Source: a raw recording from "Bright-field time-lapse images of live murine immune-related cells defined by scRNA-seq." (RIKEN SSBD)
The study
Single live mouse cells were filmed in bright field, then isolated by an automated cell picker and profiled by single-cell RNA sequencing, which gave each cell its type. One set covers three cell lines (T cell, leukemia, hematopoietic progenitor), the other primary blood mononuclear cells (CD4+ T, CD8+ T and B cells).

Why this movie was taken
It is one of many single-cell recordings pairing a cell's live appearance with its sequencing-defined type; it was not chosen for any event. This cell was typed as the T cell line; the lines were apparently imaged as a mixture (inferred from the file name). Greyscale transmitted light, Nikon Ti2-E, 20x objective, one focal plane, no marker; brightness is optical contrast and depends on focus. 30 frames, 1 min apart, 0 to 29 min. The field is a 32 x 32 µm crop, enlarged 4x from 100 x 100 pixels (0.08 µm per pixel as shown), so fine detail is interpolated. Contrast is fixed; no frames were dropped or averaged. The crop appears re-centred on the cell, so travel cannot be read. No treatment or control is recorded; medium, temperature and substrate are unknown.

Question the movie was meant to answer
What do the shape, outline and internal texture of this live cell look like over 29 min, and do they change?

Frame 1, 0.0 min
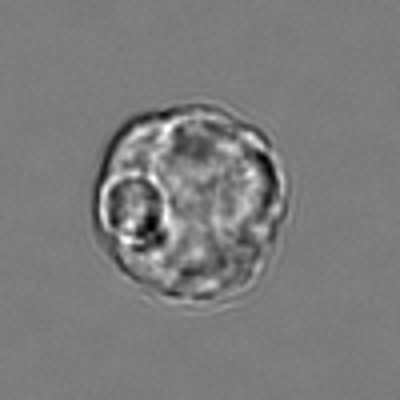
This is a single cell of a mouse T cell line, a lymphocyte adapted to continuous growth in culture. A large nucleus normally fills most of such a cell, and the thin cytoplasm around it holds mitochondria, lysosomes and other vesicles. Beneath the membrane, an actin-myosin cortex sets the shape: even tension keeps an unattached cell round, whereas local actin assembly pushes out protrusions and local loss of cortical support lets blebs form. The recording asks how steady this outline and interior are over half an hour, so that appearance can be set beside the sequencing-defined type.

The cell is now rounded and about 15 µm across, the size of a growing lymphoid line rather than a small resting T cell. Its edge is continuous, with shallow undulations but no leading edge or trailing uropod, so it is not polarized for crawling. The broad, mottled centre is probably nucleus, though no envelope can be traced with confidence. Against one side sits a sharply bounded compartment about 5 µm wide, with textured contents and dense granules at its margin. It could be a large endocytic vacuole, engulfed debris, or a body lying over the cell; one focal plane cannot decide. The intact edge suggests a living cell but does not prove it.

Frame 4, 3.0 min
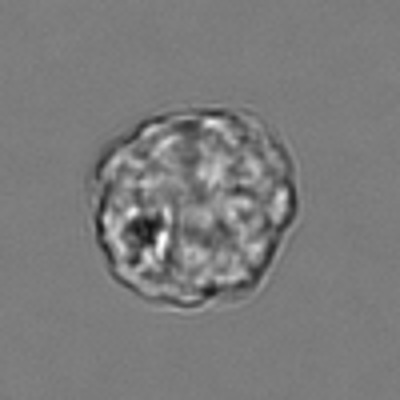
The cell is actively reworking its surface while staying rounded and close to 15 µm across. A low, pale cap already stands on one side by 1 min, becomes a sharply outlined dome by 2 min with smaller lobes beside it, and has largely flattened by 3 min, when a separate bulge stands out on a neighbouring flank. Lobes that form and subside within about two minutes suit local changes in the actin-myosin cortex. They could be small blebs, pushed out by internal pressure where the cortex weakens and pulled back as it reassembles, or actin-driven ruffles; one-minute sampling cannot separate these. No side becomes a lasting front, so the cell remains unpolarized.

The large compartment loses its sharp boundary by 1 min, yet a dense granular cluster stays on the same side through 3 min. That persistence favours material held in or on the cell over a body drifting past. The vacuole may have collapsed or fused, but a slight roll of the cell or focus shift could equally hide its edge, and the coarser internal texture carries the same doubt.

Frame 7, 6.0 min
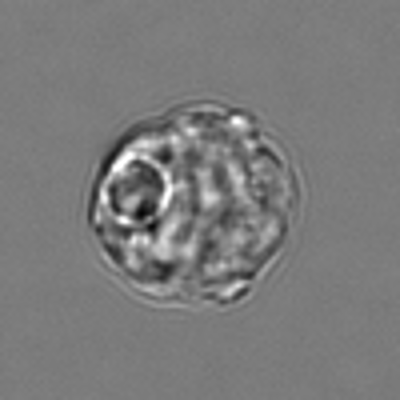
The cell keeps its large compartment: a curved boundary reappears by 4 min, looks stretched and incomplete at 5 min, and closes into a sharp circle about 5 µm wide at 6 min. This return makes the collapse or fusion I suggested at 3 min unlikely; the boundary had more probably tilted or moved out of focus. Dense granules lie along its inner margin and change arrangement between minutes, as they might in a fluid-filled endocytic vacuole or an engulfed body. An attached body overlying the cell is still possible. The compartment also sits farther along the same flank than at 4 min, consistent with a slight roll of the cell or movement within it.

The cortex remains active without choosing a front. The earlier flank bulge persists at 4 min and is gone by 5 min, when a thin, filopodium-like spike projects about a sixth of the way round the cell from where it stood. By 6 min the spike is no longer visible, and a broad dome and a small lobe on the opposite side have appeared, probably blebs or ruffles.

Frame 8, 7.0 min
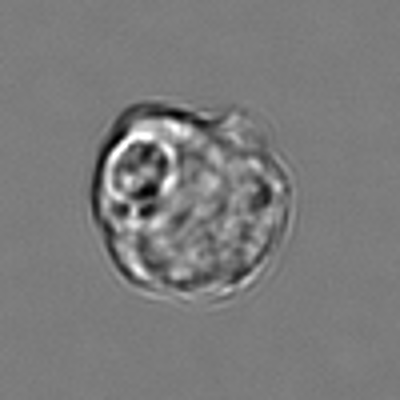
The cell carries its large compartment and the material around it as a unit. Since 6 min the compartment has shifted about 1.5 µm along its flank relative to the cell outline, keeping its sharp circular edge and roughly 5 µm width. The dense body at its inner margin keeps the same place, and two dense granules just outside also appear to have moved with it. This shared motion fits a slight roll of the cell, or cytoplasm around the compartment being pushed along by cortical contraction; the finer central mottling at 7 min could also come from a roll or a focus change. The cell edge passes unbroken outside the compartment, so a body stuck to the side is unlikely, though one lying above or below the cell remains possible.

The cortex reshapes again within the minute: the small opposite lobe is gone, and the broad dome has given way to a smooth shoulder beside the compartment. A shallow notch separates this from a faint, irregular protrusion, more like a thin ruffle than a smooth bleb.

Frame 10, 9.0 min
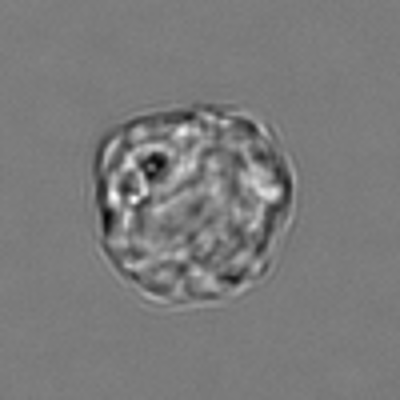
The cell keeps its large compartment sharply circular through 8 min, about 5 µm wide, while the dense body at its inner margin looks larger and only one of the two granules just outside stays distinct. By 9 min the single outline is gone, and two smaller profiles, each roughly 2–3 µm across, lie side by side: a dense one with a bright centre and a paler, bright-edged one. The vacuole could have divided or partly emptied within that minute, but its edge vanished once before and came back, so a roll carrying it out of focus is at least as likely. Streakier texture across the central cell at 9 min fits that reading. A boundary that returns intact would argue against fission.

The cortex withdraws or folds back the ruffle by 8 min, when the cell is slightly oval with an indentation on the opposite edge. It is rounder again at 9 min, with a notch on another flank, so these deformations remain brief and undirected.

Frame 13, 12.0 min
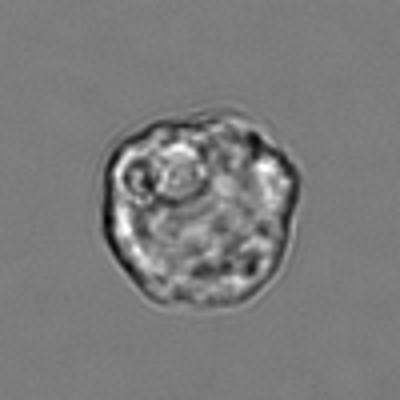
The cell brings a large compartment back: a curved inner boundary appears at 10 min, is lost at 11 min, and by 12 min closes into a circle about 4.3 µm wide, nearer the cell centre than at 8 min. It is probably the same body, which argues against the fission or emptying I considered at 9 min. Its contrast has reversed, however: through 8 min it was dark inside a bright rim, and now it is bright inside a dark surround. A smaller body, about 3 µm across, sits beside it toward the cell edge and is still dark. It is probably the dense body, which stood out as a bright-ringed profile at 10 and 11 min, so the "inner margin" placement in earlier notes may have been two bodies overlapping in projection. Opposite contrast in one frame suggests the two lie at different heights, so the cell has probably rolled and carried the larger one through the focal plane. They could be neighbouring endocytic or lysosomal vacuoles; a new fusion or separation cannot be excluded.

The cortex raises a smooth, broad-based dome at 11 min, its most prominent yet. By 12 min only a low, faint lobe remains there. This quick rise and retreat favours a bleb, though an actin-driven bulge remains possible. The cell still forms no lasting front.

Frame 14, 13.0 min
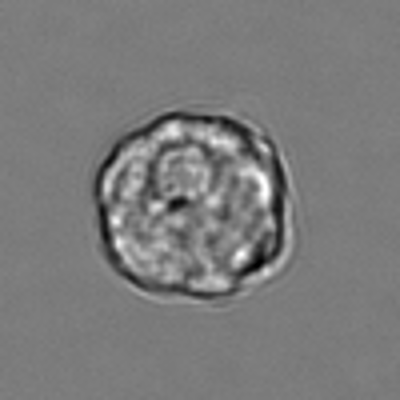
The cell holds its large compartment through another minute: it stays about 4.5 µm wide in nearly the same place beside its smaller neighbour, now with a softer rim and mottled contents. The neighbour persists as a paler, elongated profile, which supports two separate bodies rather than one compartment that divided. A compact dense granule, about 1.5 µm long, now stands out against the large compartment's inward-facing margin. It may be a lysosome or other dense vesicle carried into focus, as the softer rim suggests a small tilt or focus change; docking or fusion with the compartment cannot be judged.

The cortex draws in the low lobe left at 12 min and smooths the shoulder on the adjoining flank. Two shallow, faint bulges now lie outside dark internal lines on that side of the cell. In other cells, a bleb can lift membrane away from cortex left at its base, which would look similar, but a folded ruffle would too. The cell remains rounded and unpolarized.

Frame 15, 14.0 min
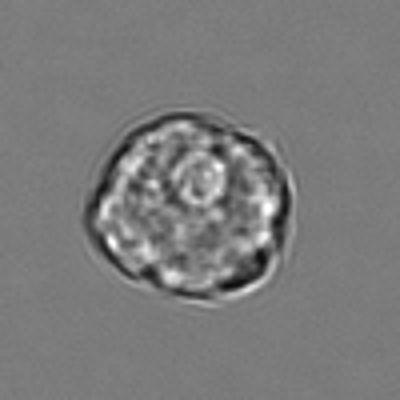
The cell shifts its large compartment about 1.2 µm toward the flank opposite the smaller neighbour, and the compartment's rim becomes sharp and circular again at roughly 4 µm wide. The dense granule at its margin is no longer distinct, and the elongated neighbour gives way to scattered granules. Losing both as the rim sharpens is most simply explained by a small roll or focus change, so it does not show fusion or digestion. The compartment's curved edge has now persisted for three minutes, as expected of a rounded vacuole or engulfed body.

The cortex draws in one of the two shallow bulges seen at 13 min. The other persists as a smooth, bright-edged rim outside a broader dark crescent, which leans toward a bleb over a separated cortex, although a folded ruffle remains possible. A blunt corner, bordered by a small notch, now projects from the opposite flank, so cortical activity has again moved around the cell without establishing a clear front.

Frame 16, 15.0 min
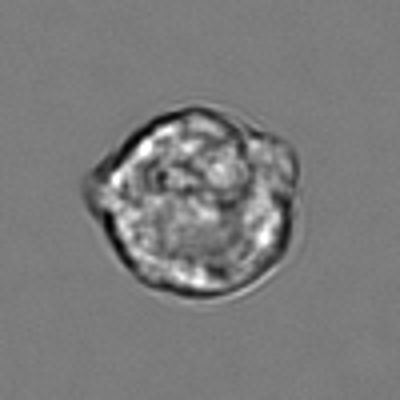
The cortex now lets two protrusions stand out on opposite flanks at once, the strongest deformation so far, stretching the cell to about 17 µm along that axis while it stays near 15 µm across the other. The larger lobe is about 4–5 µm wide and set off by a notch and a dark line at its base. Its granular interior suggests that cytoplasm has entered it, so it is probably a pressure-driven bleb or cytoplasmic bulge. The opposite protrusion is a narrower, fainter cap, about 1.3 µm tall, standing within about 15° of the blunt corner seen at 14 min; it is probably that corner grown taller, as a bleb or thin ruffle. The persistent bulge from 14 min has drawn in, leaving that edge smooth. Neither protrusion yet shows a lasting front or a uropod.

The large compartment loses its sharp rim. A mottled, bright-centred profile, probably the same body, lies nearly 2 µm closer to the larger lobe, with a dark arc around part of it. Contraction could have pushed it there, but a roll or focus change is as likely, so rupture or emptying is not shown.

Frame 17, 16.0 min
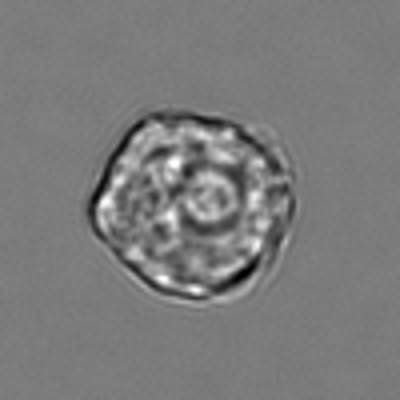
The cell reverses most of the deformation seen at 15 min, as expected if the cortex reassembled beneath the bulges and contracted. The small cap has drawn in to a blunt corner. The granule-filled lobe has shrunk to a thin, faint rim spread along its flank, outside a dark line that probably marks cortex or the edge of the cell body. Retreat within a minute supports a bleb, though the rim could be a folded ruffle or a new, shallower bleb running around the side. Neither protrusion became a front.

The large compartment regains a circular edge, which argues against rupture or emptying. It now appears as a mottled bright ring about 4 µm wide inside a dark surround, roughly 2 µm nearer the cell centre than at 15 min. This could be an engulfed body within a fluid-filled vacuole, but defocus can also make such concentric rings. Cytoplasm flowing back from the lobe could have moved it; the extensively changed surrounding texture fits a roll equally well.

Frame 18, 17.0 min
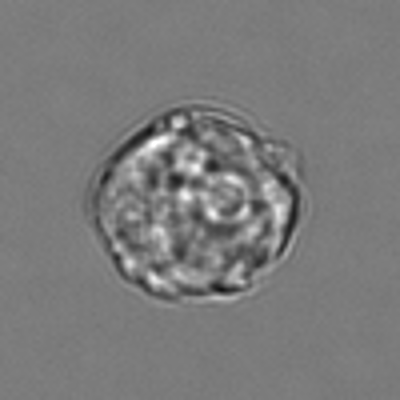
The cortex moves its activity to new sites while the cell stays rounded. The blunt corner left by the earlier cap has smoothed out. The thin rim on the opposite flank no longer stands apart: a dark edge now lies near the outer boundary with granular material directly inside it. Cytoplasm may have filled a shallow bleb as cortex reassembled under its membrane, although a folded ruffle turning out of view would look similar. Next to it, a small, faint, irregular protrusion has formed, more ruffle-like than domed. Farther around, a broad, smooth bulge rises beside a notch holding a bright granule and is probably a bleb. No lasting front results.

The large compartment remains circular, with a thinner, brighter rim and an unchanged width of about 4.2 µm, about 1.2 µm nearer the ruffled flank. Its dark surround has broken into partial arcs, which weakens my suggestion of a body inside a fluid-filled vacuole and favours a focus effect. Several dark granules now stand out beside it, probably vesicles brought into focus by the same small roll.

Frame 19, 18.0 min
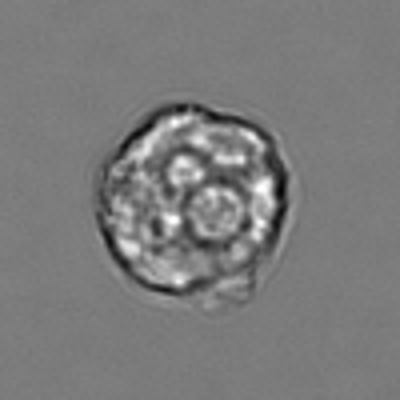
The cortex swaps one ruffle for another while the cell stays round and about 15 µm across. The irregular protrusion seen at 17 min has drawn in or folded out of view, and the broad bulge beside the bright granule has flattened to a shallow dent. A new faint protrusion, about 4 µm wide, extends beyond the darker cell edge on another flank, near the earlier notch. Its angular outline and internal lines suggest a thin, actin-driven ruffle rather than a pressure-filled bleb, although a wrinkled, collapsing bleb could look similar.

The large compartment shows a mottled interior and is still about 4.3 µm wide. Beside it, a smaller ringed body, a little under 3 µm across, stands out clearly, probably the neighbour seen earlier and now bright like the compartment. Both have shifted about 1 µm in the same direction and kept their spacing, about 4 µm, which supports two separate bodies carried by a roll or cytoplasmic flow. If it is the same neighbour, the line joining the two has turned roughly 50–55° clockwise, as viewed, since 12 min, so the interior has been turning slowly as well as tilting.

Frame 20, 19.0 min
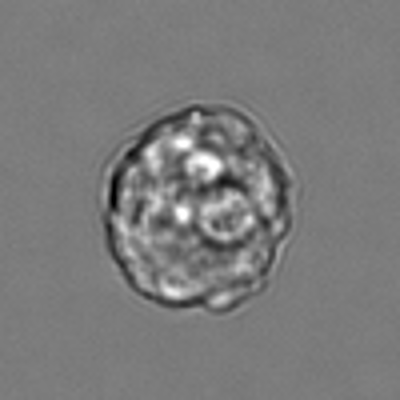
The cortex rounds off the angular protrusion seen at 18 min: a smooth lobe with a bright interior and a continuous edge now occupies that flank. A faint line at its base may mark the former cell edge. Cytoplasm may have pushed into the membrane fold, or a ruffle may have folded back against the body, so the actin-driven ruffle I favoured is now less secure than a bleb changing shape. Farther around, a small bulge about 1.5 µm wide appears beside a notch, and the shallow dent on the opposite side fills into a smooth shoulder. The cell becomes slightly oval, about 16 by 14.5 µm, still without a clear front.

The large compartment stays about 4.2 µm wide and moves a little under 1 µm, while its smaller neighbour and a bright granule shift roughly 1–1.5 µm toward the same flank. The two bodies keep their spacing while their alignment turns another 10° or so clockwise, further supporting a roll or shared cytoplasmic flow. The neighbour's ring now looks like a bright crescent, probably from tilt or focus rather than rupture.

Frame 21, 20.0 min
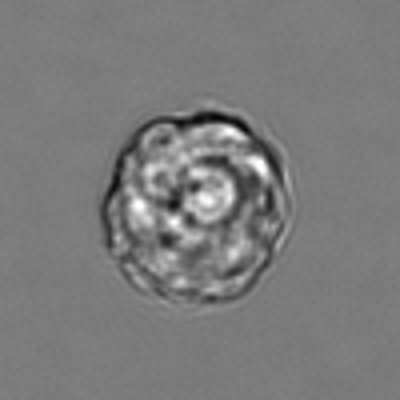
The cell turns its interior as a group: the line from the large compartment to its smaller neighbour swings by roughly 45°, while the two stay about 4 µm apart. A bright granule that lay beside them ends up about where the same rotation would place it. The swing is anticlockwise, reversing the slow clockwise turn of the previous minutes, so this is not steady circulation in one direction. It lies mostly within the plane of view rather than being a tilt. The neighbour reads as a paler ring again, so its bright crescent at 19 min was not rupture. The compartment is still about 4.3 µm wide with a newly bright centre, most simply a focus change rather than new contents.

The cortex brings the cell back to about 15 µm across as the smooth lobe largely retracts. A low, broad bulge forms on the opposite flank, and a thin rim lies outside a dark line on another, perhaps a shallow bleb or folded ruffle. The overall outline did not turn by 45°: it matches the previous one best with almost no rotation. The contents may therefore have turned beneath the cortex, although an outline remodelled within the minute could hide a whole-cell rotation.

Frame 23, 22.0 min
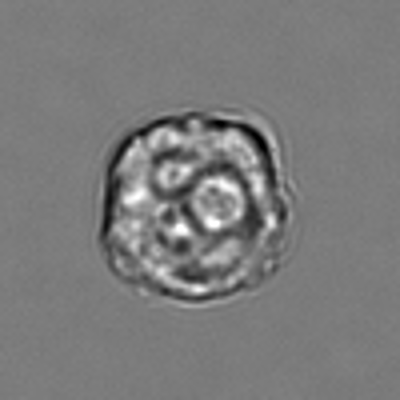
The cell now turns its contents back the other way, and more slowly. The line from the large compartment to its smaller neighbour swings about 15° clockwise over two minutes, undoing part of the 45° anticlockwise swing seen at 20 min, while the bodies stay about 4 µm apart. The nearby cluster of bright and dark granules stays beside them. This fits a slow rocking of the cell or its cytoplasm; free vesicle movement would more likely break up the group. At 22 min the compartment regains a sharp ring about 4 µm wide, with a dark band curving separately around each body. The bands further support two bodies, but focus can produce them, so they do not show an enclosing fluid space.

The cortex smooths most of the outline at 21 min, leaving a small, thin, angular protrusion like a ruffle. By 22 min that flank is irregular, the opposite side is straighter, and a small lobe lies outside a dark line near the rim seen at 20 min. It may be a new bleb or the same fold returning to view. The cell still has no front.

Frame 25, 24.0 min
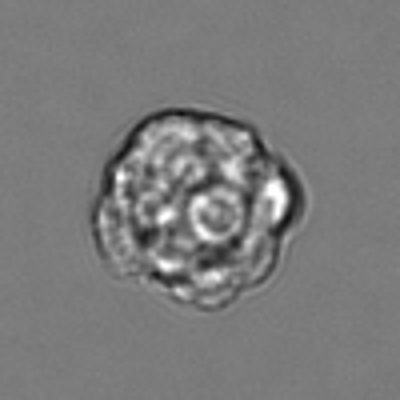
The cell keeps turning its contents clockwise together, and faster than over the previous two minutes. Relative to the large compartment, the smaller neighbour and the bright granule both swing roughly 25–35° the same way, while each stays about 4 µm from it. This brings the pair back to nearly its 19 min orientation, so the anticlockwise swing of 20 min has been undone. Such a return suits rocking of a loosely held cell, or of its contents, better than steady circulation. The large ring remains about 4 µm wide, while the neighbour fades into mottling by 24 min, probably through tilt or focus.

The cortex yields at several sites by 24 min, after a nearly round, finely scalloped outline at 23 min. The largest lobe, about 5–6 µm wide with a notch at its edge, is probably a bleb. Smaller lobes line the adjoining flank, and a granule-filled one bulges opposite; the latter may be an earlier edge bulge carried round by rotation. The large lobe stands near the site of the small 22 min lobe, so not every protrusion turned with the interior. Such widespread lobing could reflect uneven cortical tension or, less likely, early apoptosis; earlier blebs retracted, so whether these do will help decide.

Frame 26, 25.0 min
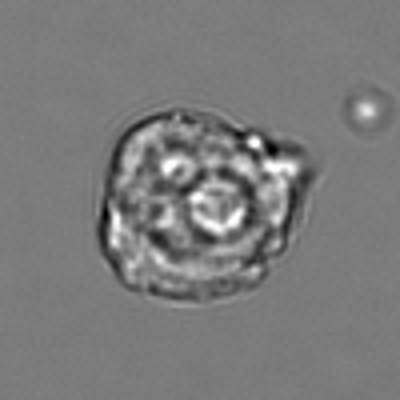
The cell reverses much of its widespread lobing within a minute. The small lobes along one flank have merged into a smoother edge, and the granule-filled bulge opposite has largely drawn in, as expected if cortex reassembled beneath them and contracted. This recovery argues against early apoptosis but does not exclude it. The largest lobe has instead grown, from about 1 to 2 µm tall, into a pointed, angular flap, with a bright granule in the notch at its base. It may be a bleb whose membrane is being drawn into a point or an actin-driven ruffle. An out-of-focus body about 6 µm from this flap is newly visible; it could be drifting debris, and nothing shows the cell shed it.

The large compartment stays circular, just over 4 µm wide. The ringed body beside it is probably the neighbour returning to focus, so its fading at 24 min was not loss. It and the bright granule have both turned about 10–15° anticlockwise, reversing the turn of the previous minutes. The flap lies about 15° farther round in the same sense than the lobe did, and the outline as a whole matches better with that rotation, so here the whole cell probably turned.

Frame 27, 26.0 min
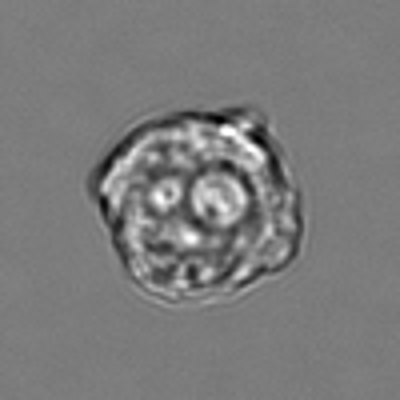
The cell turns its contents faster again: about the large compartment, the smaller neighbour and the bright granule both swing roughly 35–40° the same way, while staying about 4 µm from it. The flap on the outline appears to have gone round with them. A smaller, fainter protrusion now stands about 35–40° along the edge, as expected if that flap rotated while retracting. If they are the same structure, whole-cell rotation becomes likelier than circulating cytoplasm alone, although a new ruffle cannot be excluded.

The cortex has otherwise drawn in most of the flap's flank, which further weakens an apoptotic reading. A low, pale lobe persists beside a notch on another flank, and a small corner has formed opposite it, so no front has been chosen. Both vesicle-like bodies keep sharp, round edges, about 4.4 and 2.7 µm wide. The out-of-focus body is gone from the field, which supports drifting debris rather than material attached to the cell.

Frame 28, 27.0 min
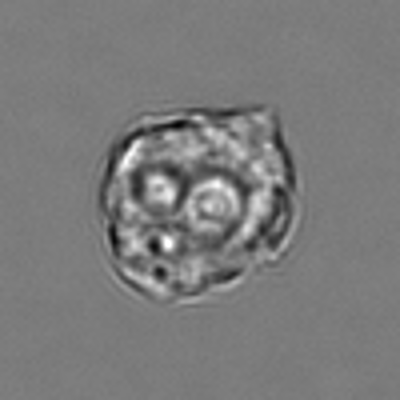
The cell turns its contents back: about the large compartment, the smaller neighbour and bright granule swing roughly 10–15° clockwise, opposite to the previous two minutes. The protrusion on the edge lies about 15° back in the same sense, which suits the whole cell rocking. The granule also lies nearly 1 µm farther from the compartment, so the group is not perfectly rigid; a tilt or local cytoplasmic flow probably adds to rotation. Both bodies stay round, and the concentric rings now inside the large one are more likely focus than new contents.

The cortex lets the faint protrusion grow again, into a broad, pointed corner with granular material behind it. Its filling suggests cytoplasm pushed into it, though actin may hold its angular tip. If it is the lobe that rose at 24 min and the flap of 25 min, this one site has stayed active for about three minutes. On a neighbouring flank, the pale lobe narrows to a crescent outside a dark line, perhaps a bleb retracting over reforming cortex, while the small corner opposite smooths out. This continued local turnover still gives no lasting front.

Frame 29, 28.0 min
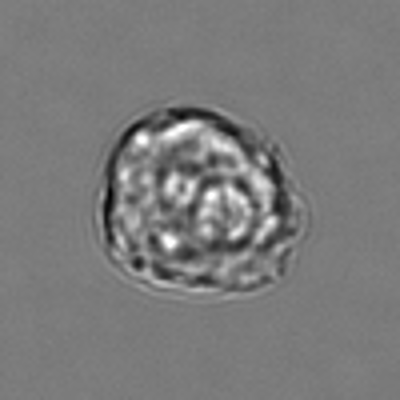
The cortex draws in most of the pointed corner within a minute, showing that even a granule-filled protrusion is temporary. A small, ragged remnant, about 2 µm closer to the cell centre, lies roughly 15° around the edge. The smaller neighbour and bright granule swing about 12° around the large compartment in the same sense, so slow whole-cell rotation still fits. A dark granule near the edge swings more and lies about 1 µm farther out, again suggesting tilt or local flow too.

On the adjoining flank, a faint, smooth lobe about 3 µm wide rises outside the dark cell edge, probably a shallow bleb. Granular material now fills the earlier notch beside it, either cytoplasm pushed in or an edge feature carried round. The cell remains about 15 µm across, without a front.

A dark line now splits the large compartment's bright interior, but its surrounding boundary remains single. The interior and cell edge changed contrast together, so focus or tilt is likelier than division.

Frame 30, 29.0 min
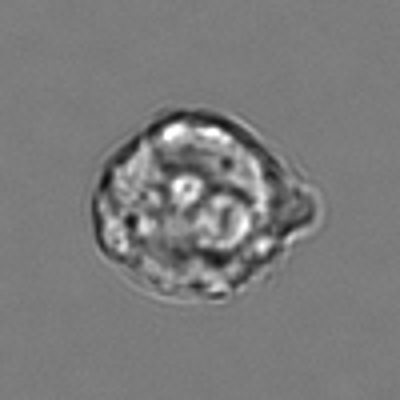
The cortex lets the faint lobe from 28 min grow into a clear, smooth-capped protrusion about 3.5 µm wide and 2–2.5 µm tall, while the flanks on both sides draw in: the ragged remnant smooths and the granular bulge disappears. Contraction next to a weak site could drive cytoplasm outward there, so a bleb is likely, though dark internal lines also allow a ruffle. The cell is now nearly 18 µm along this axis. The recording ends before retraction or a lasting front could be seen.

The smaller neighbour swings about 12° around the large compartment, still about 4 µm away, fitting continued slow rotation. The bright granule apparently swings about twice as far and lies about 1 µm farther out, so local flow or tilt again adds to rotation. The dark line inside the compartment persists, making real internal structure more plausible than I allowed at 28 min.

Over 29 min, this cell stays broadly rounded while its surface repeatedly remodels, and both bodies recur; nothing here establishes division or apoptosis.

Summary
This T-line cell stays rounded, about 15 µm across, while its surface and interior keep moving. An actin-myosin cortex normally holds such a cell under tension. Local weakening lets pressure push out blebs, and local actin assembly makes ruffles. Here, most domes and angular folds form and retreat within a minute or two on changing flanks, in line with the 1–2 min reported for bleb retraction in other cells (PMC4632591). A prominent dome rises at 11 min and opposite protrusions stretch the cell at 15 min; both largely recover in the next frame. Several lobes appear at 24 min and most are gone a minute later, but the largest grows into a flap and seems to persist as a corner until 27 min. At 29 min a new lobe, over 2 µm tall, remains unresolved when recording ends.

A compartment just over 4 µm wide, with a bright rim about 5 µm across when first seen, fades and returns repeatedly. Between 8 and 16 min it moves from the flank toward the cell centre and its contrast reverses, as expected if the cell rolled and carried it through the focal plane. A smaller ringed body, seen beside it from 12 min, stays about 4 µm away whenever it is clear from 18 min on. The pair rocks rather than turning steadily: about 65° clockwise from 12 to 19 min, 45° anticlockwise at 20 min, 40° clockwise by 24 min, 50° anticlockwise by 26 min and 35° clockwise by 29 min. From 19 to 29 min the net turn is only about 20°. I saw no division, lasting polarity or established death.

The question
The cell is broadly round with an uneven, lobed outline. Its interior is mottled and granular, and contains one large circular compartment and a smaller body. Overall size and roundness persist, and the compartment's width is steady from 12 min on, but the outline changes in almost every minute. Compare 0, 12, 17, 24 and 29 min; 15–16 and 24–25 min show rapid recovery. Texture also changes, although rotation and focus explain an unknown share.

The movie answers the outline question clearly, within its one-minute sampling, and the internal question only partly: one unlabelled plane cannot identify the nucleus, the compartments or changes in their contents. Two other T-line cells from the same study also stay compact while their outlines are reshaped, one with large lobes, so surface remodelling is not peculiar to this cell; three cells cannot show what is typical.

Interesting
1. The large compartment may be an endocytic vacuole or engulfed debris, perhaps including a dying neighbour's fragment. A large nucleolus is less likely, because early on it reached within about 1 µm of the cell edge. Its persistence is well supported, though it was out of view around 9–11 min; its identity and position inside the cell are not. Z-stacks with a membrane dye would test enclosure, fluorescent dextran uptake, LysoTracker acidity, and labelled neighbours engulfment.

2. The interior turned back and forth as a group. The outline seemed to turn with it at 25 and 26 min, but not during the 45° swing at 20 min. Passive rocking of a loosely attached cell is my leading guess; contents turning beneath the cortex could contribute. Confidence in shared, reversing turns is high, but low for their cause. Surface-bound beads, a nuclear dye and fast z-stacks, with and without actin inhibition, could separate these.

3. Lobing recovered instead of progressing, suggesting reversible cortical instability rather than apoptosis (moderate confidence). It could be normal for the line or a response to imaging. LifeAct with a membrane marker, ROCK and Arp2/3 inhibitors, a caspase reporter and reduced light exposure would test this.

